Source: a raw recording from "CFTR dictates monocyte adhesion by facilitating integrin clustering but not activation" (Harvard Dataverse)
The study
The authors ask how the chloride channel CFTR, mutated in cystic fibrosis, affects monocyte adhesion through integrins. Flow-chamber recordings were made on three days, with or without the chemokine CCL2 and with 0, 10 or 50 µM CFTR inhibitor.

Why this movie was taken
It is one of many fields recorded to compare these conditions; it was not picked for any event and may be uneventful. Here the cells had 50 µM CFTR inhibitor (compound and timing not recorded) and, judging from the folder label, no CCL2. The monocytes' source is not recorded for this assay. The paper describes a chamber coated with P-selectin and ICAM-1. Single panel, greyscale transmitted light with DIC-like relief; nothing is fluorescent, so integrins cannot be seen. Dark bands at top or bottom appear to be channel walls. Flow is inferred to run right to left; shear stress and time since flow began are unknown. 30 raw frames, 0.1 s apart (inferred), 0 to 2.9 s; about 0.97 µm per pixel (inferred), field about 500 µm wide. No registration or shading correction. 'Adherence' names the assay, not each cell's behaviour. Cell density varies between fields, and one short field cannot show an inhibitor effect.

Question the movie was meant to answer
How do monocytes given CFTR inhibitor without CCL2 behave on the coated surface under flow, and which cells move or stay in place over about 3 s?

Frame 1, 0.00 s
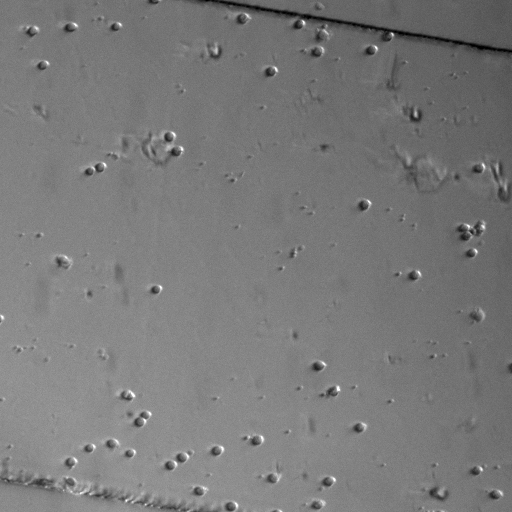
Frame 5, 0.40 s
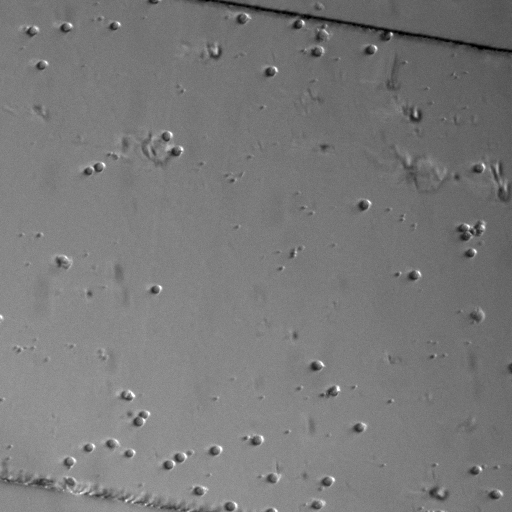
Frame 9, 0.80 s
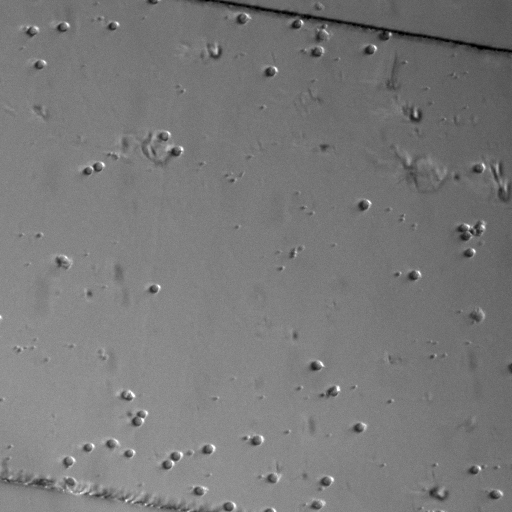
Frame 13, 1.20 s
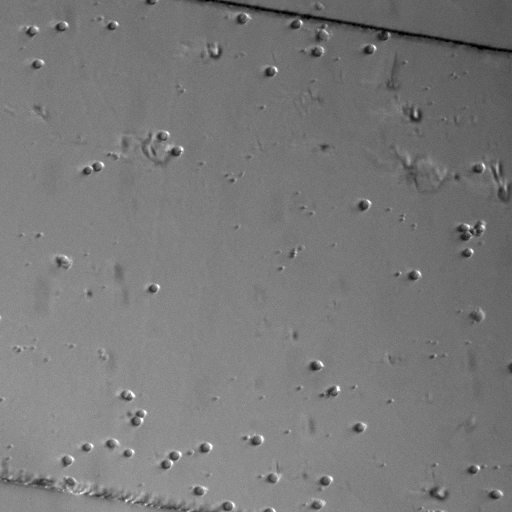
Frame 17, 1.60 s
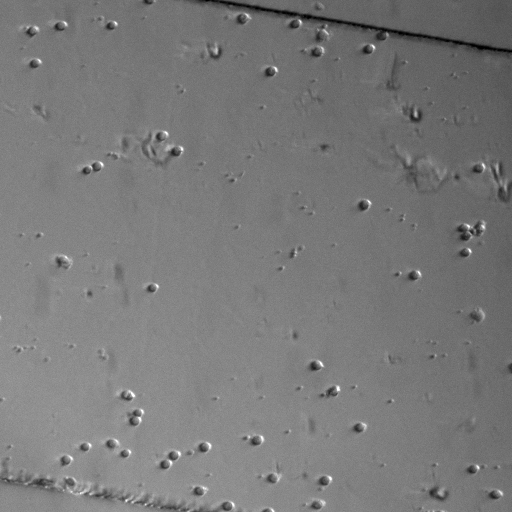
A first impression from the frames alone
The marked rolling cell appears to turn about the vertical axis, which pure rolling cannot do. The frames show the nub on the wall-side flank at the start and on the leading side from about 2.0 s, after roughly 9 µm of total travel. The notes count this as rolling. Rolling about an axis across the flow would conserve the nub's cross-stream offset, yet that offset appears to fall from about one cell radius to near zero. The cell therefore probably yawed or pivoted, perhaps around an off-centre tether on the side away from the wall. Faster flow away from the wall should turn it the other way, so wall shear alone is a poor explanation. Movement of the nub along the cell surface, or loss of one nub and appearance of another, would also fit. If the cell yawed, slow travel here mixes pivoting with rolling.

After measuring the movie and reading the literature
Bump on rolling monocyte swings to the front
On one slowly moving monocyte, a small bump on its side ends up pointing straight downstream, which a fixed bump on a simply rolling cell cannot do, but the movie cannot tell whether the flow swept a flexible bump forward, a second bump came into view, or the whole cell turned.

No test available here can show why the bump moves; only its movement is established, in one cell.

That monocyte creeps about 10 px (roughly 10 um) in 2.9 s near the lower wall. Its nub starts on the wall-side flank and ends on the leading side. Drift, tracking error and choice of cell template are far too small to explain this.

The first reader's observation holds, but its timing needs correcting. Through frame 19 the nub keeps its cross-stream offset, 4.3-5.3 px, while edging forward, as expected of a nub near the end of the rolling axis. In frames 19-21 it steps forward, and by frame 30 its offset is near zero and it points within 2 deg of the flow. Flow directions from 5 to 20 deg do not rescue conservation. A rigid nub on a purely rolling cell fails. Fixed debris is excluded because the nub outruns the cell.

The causes are harder to separate. A pivot about an off-centre tether should carry the cell sideways as it turns. The cell drifts 1.2-1.4 px from the wall, but nearly all of it precedes the fast turn, and other cells drift early by similar angles. Inner texture gives no reliable independent rotation once the nub is masked. A contact beneath the cell could still permit yaw; I give yaw 25%.

A flexible nub swept downstream gets 40%: it ends further from the cell centre, relaxes to the streamline in about half a second, and the cell leaps forward. Against it, the leap lags the step, no stalk is seen, and the nub first resisted the flow for 1.9 s.

Two nubs handing over gets 30%. The abrupt step, dimming and poor fits favour it, but fitting two nubs finds no consistent pair, and the later nub alone still loses 2.2 px of offset. Projection into one plane hides height and could hide a handover.

One comparison exists. An attached nub on an untreated cell kept its flank position over about 6.5 px of travel. So 1 of 2 attached nubs swings, with no repeat in four other movies and a weak screen. Nothing follows about the inhibitor.

The behaviours are known in kind. The nearest paper opened, PMC4928115, describes pivoting towards new off-centre tethers, forward jumps when tethers break, and freed tethers aligned with flow in neutrophils. What remains new is one short track. The source paper could not be opened; its record mentions none of this.

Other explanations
1. Two nubs handing over at frames 19-21, about 30% (raised after). For: offset conserved until frame 19, then a one-frame step of about 1.7 px across and 2 px along; dimming and poor fits just before. Against: two-dipole fits of frames 15-24 cut the misfit by only about 9-28% and never place one nub at each of the two expected sites; and within frames 21-30 the offset still falls 2.4 to 0.2 px, pure rolling leaving rms 0.69 px.
2. Whole-cell yaw or pivot about an off-centre tether (the reader's view), about 25%. For: clockwise sense, opposite to lateral wall shear; relaxation to the flow axis; such pivots stated in print. Against: an anchor about one radius away swinging some 70 deg should move the cell about 4-5 px sideways (inference); measured 1.2-1.4 px, nearly all by frame 17, with almost none during the fast turn. Inner-texture rotation is +2.5 to 3 deg/frame at r<4 but 1.0-1.5 with the nub sector masked and 0.8-1.3 in sectors it never visits; other moving cells range -8.4 to +3.9. An anchor under the cell would evade the sideways test.
3. One rigid nub in pure rolling, <5%: cross-stream rms 1.86 px. A tilted fixed axis improves this to 0.56 but leaves 0.77 px lengthwise.
4. Fixed debris being passed: excluded; the nub moves about 17 px left in the lab frame, further than the cell.
5. Processing: template splice excluded; drift and tracking excluded for the size of the change. Projection matters: only two coordinates are seen, so height, rolling angle and handover behind the cell are hidden. DIC shading may cause the dimming at frames 17-20. The 2.9 s excerpt hides what came before and after.

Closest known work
PMC4928115 (opened, passages) is nearest: mouse neutrophils on P-selectin. It says sideways movement is expected when the key anchor is off-centre, that a cell will pivot until its centre is downstream of a new tether, that tether breaks give forward microjumps, and that freed tethers become slings aligned with streamlines ahead of the cell. Same: alignment with flow, forward leap, pivot idea. Differs: neutrophils, 10 dyn/cm2, membrane dye, micrometre-long tethers; here a short nub and no visible tether. Left as new: only a frame-by-frame nub track on one monocyte with unresolved cause.
PMC5349612 (opened): tracks internal spots in rolling HL-60 cells; nearly straight paths and repeated rolling about one circumference. Same: markers read rotation. Differs: passages read treat one rolling angle, not yaw.
PMC8230032 (opened, passages): review; detached tethers swing to the front as slings.
PMC4474963 (abstract only): simulated neutrophils with pseudopods on P-selectin.

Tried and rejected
Body-texture rotation: indecisive; drops when the nub is masked, other moving cells give both signs, static cells carry no signal (cc 0.05).
Early travel direction as evidence of pivoting (26 deg in the first 13 frames): other cells in the field reach 20-29 deg.
Automatic fixed-versus-attached scoring: not discriminating. Its forward-moving candidates were viewed: main 21 is a neighbour nearing the cell, main 40 lies by the wall, main 16 and other4 5, 8 and 18 show no clear nub, other6 15 is a true attached nub that does not swing.
Two-dipole fit: no consistent second nub.
Nub position in frames 18-20: not trusted.

